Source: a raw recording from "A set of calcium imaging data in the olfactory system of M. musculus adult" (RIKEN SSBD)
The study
Two-photon GCaMP imaging in living adult mice of olfactory sensory neurons, their axon terminals in bulb glomeruli, and mitral/tufted cells, comparing activity during nasal airflow (natural breathing, artificial sniffing or continuous flow) and during odors at several dilutions.

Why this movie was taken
One of many recordings, not chosen for what it shows; it may be uneventful. It shows olfactory bulb mitral/tufted cells (dendrites in glomeruli, inferred); GCaMP variant not recorded. Inferred conditions: valeraldehyde 1:1000, one artificial sniff per 0.6 s, first of six odor presentations at about 48 s (estimated from signals in sampled trials). Both panels show the same 509 x 24 µm strip, 0.66 µm per pixel, enlarged 3x. Top: fluorescence (gray, lightly smoothed). Bottom: dF/F against the 41-46 s mean, blurred 4 µm, detector offset not subtracted; black no change, red +30%, yellow +80%, white +150% or more, blue -25%, cyan -50%. Each of 188 frames averages 3 scans, 0.106 s apart; excerpt 41.0-60.8 s of 315 s. No motion or bleaching correction.

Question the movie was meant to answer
Does fluorescence change with sniffs or around the estimated odor time, where along the strip, in which direction, and with what timing?

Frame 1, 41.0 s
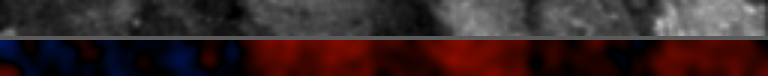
This strip probably crosses several glomeruli of the olfactory bulb, where mitral and tufted cells spread their apical dendritic tufts. The GCaMP-bright patches, roughly 60-90 µm wide and split by darker gaps, fit single mouse glomeruli separated by periglomerular cells and sparsely labelled neuropil. From other work, each glomerulus collects axons of sensory neurons sharing one odorant receptor. Their glutamate depolarizes the tufts, calcium enters and GCaMP brightens, while local interneurons restrain both the axon terminals and the tufts. Airflow alone can drive this circuit, since some sensory neurons respond to mechanical force. The experiment asks how that airflow rhythm, here probably one sniff per 0.6 s, interacts with valeraldehyde, expected near 48 s.

No odor is expected yet, but the tufts are not uniform. The middle glomerulus, the next bright one and the brightest one at the far end all sit modestly above their own 41-46 s mean, while the glomerulus between the last two is near its mean and the dim opposite end is slightly below. This could be a sniff-locked calcium rise in a subset of glomeruli, but spontaneous activity or slight tissue movement could do the same. One frame cannot show rhythm, so the next sniff cycles are the test.

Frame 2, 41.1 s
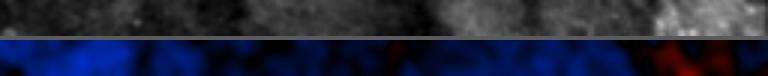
Most of the tufts dim together within about 0.1 s. The bright glomerulus falls furthest, from about 13% above its 41-46 s mean to 6% below, and the middle one goes from about 11% above to slightly below. The dim opposite end, which started near its mean, reaches the lowest level, about 13% below. Only part of the brightest far-end glomerulus stays above its mean.

Calcium being pumped out of the tufts after a sniff could lower GCaMP fluorescence this much. In other work GCaMP6f in sensory terminals and in mitral and tufted cells follows sniffs taken two to four times a second [PMC7378796], although the variant used here is not recorded. A small shift in focal depth is the alternative, and a slight tilt could spare one end. The companion recording of this strip under continuous airflow lacks swings of this size, which argues against heartbeat or free breathing as the source, but air pulses could still nudge the tissue. The dip neither confirms nor rules out my earlier suggestion of a sniff-locked rise. If it returns every 0.6 s, it would show coupling to the sniff, though not by itself whether neurons or movement cause it.

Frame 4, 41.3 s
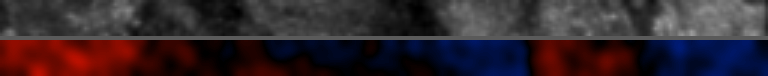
Neighbouring glomeruli now go different ways, so the tufts are not simply recovering from a shared dip. The dim end climbs from about 13% below its mean through near-baseline to roughly 16% above, and the glomerulus just before the brightest one also rises, to about 8% above. Meanwhile the brightest one slips to about 7% below its mean. The bright glomerulus before that pair fell to about 20% below before mostly recovering.

The rises largely stop at the dark gaps, as expected if each glomerulus receives its own receptor-specific sensory input, and calcium entry could brighten GCaMP this fast. The tufts could therefore be following the sniff at different phases. A fall cut short by a quick rise, as in the bright glomerulus, is what clearance interrupted by fresh calcium entry would give. Puncta stand out more in the rising glomeruli, which either brighter dendrites or a focal shift could produce, so movement remains possible. These staggered minima weaken my earlier picture of one shared dip; a repeated order at 0.6 s would show sniff locking.

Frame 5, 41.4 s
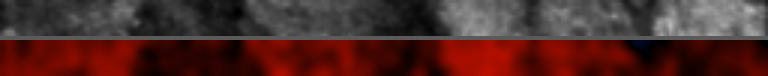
Nearly all the tufts now sit above their 41-46 s mean, so the staggered pattern of the last frame has given way to a shared rise. The bright glomerulus before the far-end pair changes most, from somewhat below its mean to roughly 25% above in about 0.1 s. The middle and brightest glomeruli also rise, while the dim end was already high and stays there, so it led the others by about one frame.

A sniff reaching many receptor types could excite these glomeruli almost together, with small differences in delay, and calcium entry can raise GCaMP this quickly. The dark gaps change less, which fits tuft activity, but a focal shift would also alter bright neuropil most, and undersubtracted detector offset mutes dF/F in dim areas. The bright and middle tufts were also high at 41.0 s, only 0.3-0.4 s ago, which is short for a 0.6 s rhythm, so sniff locking remains unproven.

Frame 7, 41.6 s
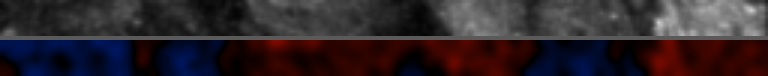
The glomeruli dim in sequence, and those that brightened first also fall first. The dim end and the glomerulus just before the brightest one led the rise at 41.3 s and have now dropped to about 3-5% below their means. The middle glomerulus and the bright one next to it kept climbing until about 41.5 s, the latter to roughly 25% above, then fell back to 5-8% above. The brightest glomerulus, late throughout, still sits modestly high.

This repeated order suggests that each glomerulus holds its own phase. In other work, mitral and tufted cells have distinct sniff phases [PMC7378796], which sensory input and local inhibition could set. The early glomeruli are not neighbours, which argues against simple tilt. The dim end's drop, about 13% in 0.1 s, needs a fairly fast GCaMP, so focal movement could still contribute. I called the 41.0 s highs too close for a 0.6 s rhythm; with the later peak, the spacing is at least 0.5 s and could fit, but one cycle cannot establish locking.

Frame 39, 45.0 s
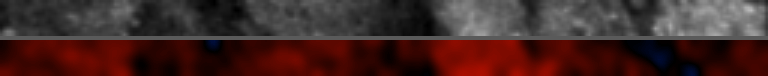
The mitral and tufted tufts are still cycling before the expected odor, and each glomerulus keeps its place in the sequence. The dim end and its narrow neighbour rise and fall first, with the glomerulus just before the brightest one only about 0.04 s behind. The middle and bright glomeruli follow the dim end by about 0.1 s, and the brightest trails it by about 0.15 s. The bright one swings most, from about 23% above its mean to 22% below in roughly 0.3 s, and is now back near 17% above. This closely matches 41.4 s, 3.6 s or six sniffs earlier, with no obvious lasting baseline change.

The tufts are therefore locked to a rhythm of 0.60 s, the expected sniff interval. The shared dip at 41.1 s now looks like one phase of it, rather than an isolated focal shift. Receptor-specific airflow sensitivity and local inhibition could set the delays. The same strip under continuous airflow shows no such rhythm, so it depends on the pulsed air rather than on heartbeat or free breathing. Movement caused by the pulses themselves could still add to the swing, though delays that differ between glomeruli would be an odd result of one shared movement.

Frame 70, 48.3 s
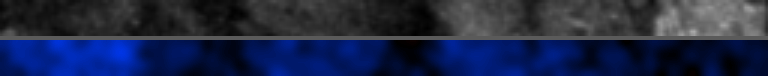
The mitral and tufted cells are still in the pre-odor sniff pattern, and valeraldehyde has no clear effect yet, although its onset is expected at about this time. The tufts complete roughly one trough-to-trough cycle in 0.6 s. The dim end and its narrow neighbour lead, the glomerulus before the brightest follows closely, and the brightest lags and is now nearest its mean. The rest have swung from their 45.0 s highs to about 7-16% below their means, but this is a different phase, not a sustained loss of activity.

The order persists, so airflow-driven input and local inhibition probably still set each glomerulus's timing. One change does build up. In the glomerulus before the brightest, a process about 20 µm long begins to stand out near 46.2 s and then flares with every sniff, to about 25-33% above its mean, against roughly 6-21% in earlier sniffs. The surrounding tufts change little. It could be a single dendrite responding more strongly or one that has drifted into focus. Because it starts about 2 s before the expected odor, it is not evidence of an odor response, which should change the peak, phase or baseline of several glomeruli.

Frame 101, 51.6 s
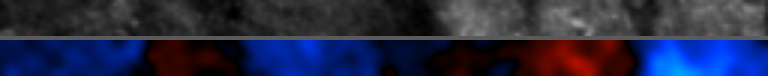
The mitral and tufted cells have fired a strong response, probably to valeraldehyde, and are now in the trough that follows. Between 48.8 and 49.0 s the middle glomerulus jumps to about 60% above its mean, then passes 150%, the top of the scale, and stays there for about 1 s. The dim end, its narrow neighbour and the brightest glomerulus start within the same 0.1 s. The dim end peaks twice, near 85% and 110%, and the brightest twice, near 60-65%, while the narrow one reaches only about 20%. The glomerulus before the brightest joins about 0.2 s later with one peak near 60%. The bright glomerulus hardly exceeds its usual sniff peaks but loses its troughs. Such graded sizes and delays fit receptor-specific sensory drive.

The excitation collapses from about 50.0 s, and all are below their means by 50.8 s. Near 51.4 s the deficit reaches about 20% in the middle, 28% at the dim end, 39% in the brightest and 45% in the bright glomerulus. The bright one skips the sniff due near 51.0 s, then returns to its mean at 51.6 s. The middle, dim and brightest tufts cycle only weakly, whereas the narrow neighbour and the glomerulus before the brightest keep nearly their normal rhythm. Local inhibition, a potassium current after firing or weaker sensory glutamate could all do this; in other work suppressed calcium in these cells nearly always came with suppressed glutamate input [PMC8059884]. Uniform bleaching would not spare two glomeruli.

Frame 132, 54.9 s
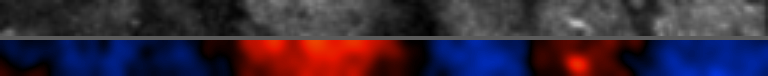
The mitral and tufted tufts have moved from widespread suppression to a mixed state, and the middle glomerulus has reversed completely. It resumes cycling near 52.2 s, and in the latest sniffs it runs from about 10% to 70% above its 41-46 s mean. Its swing is more than twice the pre-odor size and its floor is raised. The dim end cycles again with a somewhat larger swing, from about 14% below to 26% above, and the bright glomerulus once more swings around its mean. The brightest still stays about 3-24% below its mean, while the neighbour before it rises to a lasting elevation, 9-37% above, with its sharp process peaking near 60%.

Most of the old order survives, with the dim end early and the middle, bright and brightest glomeruli later. The raised neighbour of the brightest breaks it: it used to follow the dim end by about 0.04 s and now leads it by about 0.05 s, across its whole width and not just at the process. Sniff timing can therefore shift along with response strength, perhaps because extra excitation brings these tufts to threshold sooner. The middle tufts could be showing rebound after suppression, or delayed or lingering odor excitation. A smaller lasting rise in the same two glomeruli under continuous airflow shows that it does not require sniff pulses. Opposite changes in neighbours make a general focal shift unlikely.

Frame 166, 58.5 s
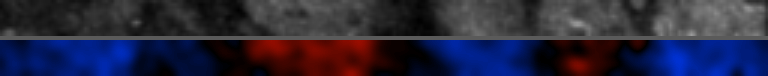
The mitral and tufted cells are starting to settle back toward their pre-odor sniff pattern, with the middle glomerulus still the most strongly driven. Its sniff cycle now runs from about its 41-46 s mean to 50% above, compared with roughly 10% to 70% around 54.9 s, so both its floor and its peak have come down. The bright glomerulus swings from about 26% below to 13% above its mean, and the dim end cycles on both sides of its own. The brightest still cycles weakly below its mean, by about 5-20%. The glomerulus before it stayed raised through most of this interval, with its process reaching about 60% above its mean in most sniffs until 57.5 s; only in the last sniffs do both decline, the process to about 43%.

The dim, middle, bright and brightest glomeruli keep their order within the sniff. The raised one still leads the dim end, now by about 0.08 s, so its timing has changed as well as its strength. Fading excitation could explain the middle tufts; lasting several seconds, it was not one rebound burst. Lingering inhibition or reduced sensory input could hold the brightest tufts down. Bleaching could add to that deficit, but cannot explain their partial recovery since 51.6 s.

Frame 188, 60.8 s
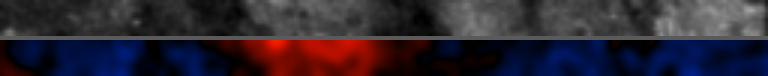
The mitral and tufted cells have largely recovered their sniff-by-sniff pattern, but the middle glomerulus still carries an after-effect of the probable odor response. Its tufts now fall to about 5% below their 41-46 s mean between sniffs, then climb to roughly 40% above. Floor and peak have both come down since 58.5 s, while the swing between them has narrowed only slightly. The sustained calcium elevation is therefore fading before the sniff-driven part, perhaps because lingering odor or reduced local inhibition still strengthens each airflow input. The glomerulus before the brightest loses its elevation in these same seconds: its peaks fall from about 25% to 5% above its mean, and its process from about 49% to 12%, so by the last sniff it hardly stands out.

The dim end and that neighbour of the brightest again rise first, with the middle and bright ones peaking about 0.1 s after the dim end. The bright tufts jump about 27% in 0.1 s but dim over about 0.3 s, which suits calcium entry followed by clearance, though pulse-driven movement could still add. The brightest tufts remain about 3-20% below their mean; lingering inhibition or bleaching could explain that. Only the later odor presentations could show whether this sequence repeats.

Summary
Sensory axons sharing one odorant receptor excite mitral and tufted tufts in each glomerulus, while local interneurons restrain them. Before odor (41.0-48.8 s), the tufts cycled every 0.60 s. The dim end and its narrow neighbour led, the glomerulus before the brightest followed within 0.05 s, the middle and bright ones by 0.1 s and the brightest by 0.15 s.

At about 48.9 s the middle glomerulus jumped past 150% above its mean and stayed there until about 50.0 s. The dim end (about 110%) and the brightest (about 65%) rose with two peaks each, the glomerulus before the brightest (about 60%) joined 0.2 s later, and the bright one merely lost its troughs. All were below their means by 50.8 s, deepest near 51.4 s at 20-45% below in the middle, dim, bright and brightest glomeruli. Suppression thus followed excitation in most of them. From 52.2 s the middle tufts cycled with larger swings, peaking near 70% around 55 s and 40% by 60.7 s. The glomerulus before the brightest stayed raised until about 59 s, while the brightest remained low.

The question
The movie answers most of it. Fluorescence follows a 0.60 s rhythm in every glomerulus, swinging about 8-22% either side of the mean, and the same strip under continuous airflow lacks that rhythm. The rhythm therefore depends on pulsed air, not heartbeat or free breathing. No sniff trace is shown, and movement caused by the pulses cannot be fully excluded.

Around the expected odor time the first change is upward, starting at 48.9 s almost together in the dim end, its narrow neighbour, and the middle and brightest glomeruli. The lasting change differs by place: up in the middle glomerulus and the one before the brightest, down in the brightest. The continuous-airflow recording repeats the large early rise in the middle, dim and brightest glomeruli and these lasting directions, which makes odor the likely cause. Its bright glomerulus, however, rose to about 90%. Odor timing is estimated, and each recording contributes one presentation.

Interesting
1. The middle tufts' sniff-locked swing stayed about twice its pre-odor size for over 8 s with almost unchanged phase, whereas the glomerulus before the brightest moved about 0.1 s earlier, from just behind the dim end to ahead of it. Odor can therefore alter gain and timing separately. I am confident of both changes, not their causes: lingering odor, stronger sensory input or weaker inhibition could contribute. Recording odor concentration and imaging sensory terminals alongside tufts would separate these.

2. During the trough the rhythm shrank to a third or half in the middle, dim and brightest glomeruli, and the bright one skipped a sniff, but two others kept cycling. Interneurons recruited by the burst, a post-spike potassium current or reduced sensory glutamate could do this; in other work, suppressed calcium in these cells nearly always came with suppressed glutamate input [PMC8059884]. I have moderate to high confidence that this is biological. Imaging glutamate on the tufts while blocking GABA receptors locally would test it.

3. A process about 20 µm long in the glomerulus before the brightest began flaring with each sniff at 46.2 s, before the odor, and reached about 60% above its mean until 57.5 s. It could be one dendrite driven differently from its neighbours. Confidence is low, because drift into focus could contribute to the early change. Sparse labelling with a calcium-insensitive red marker would show whether it is one cell and control for movement.

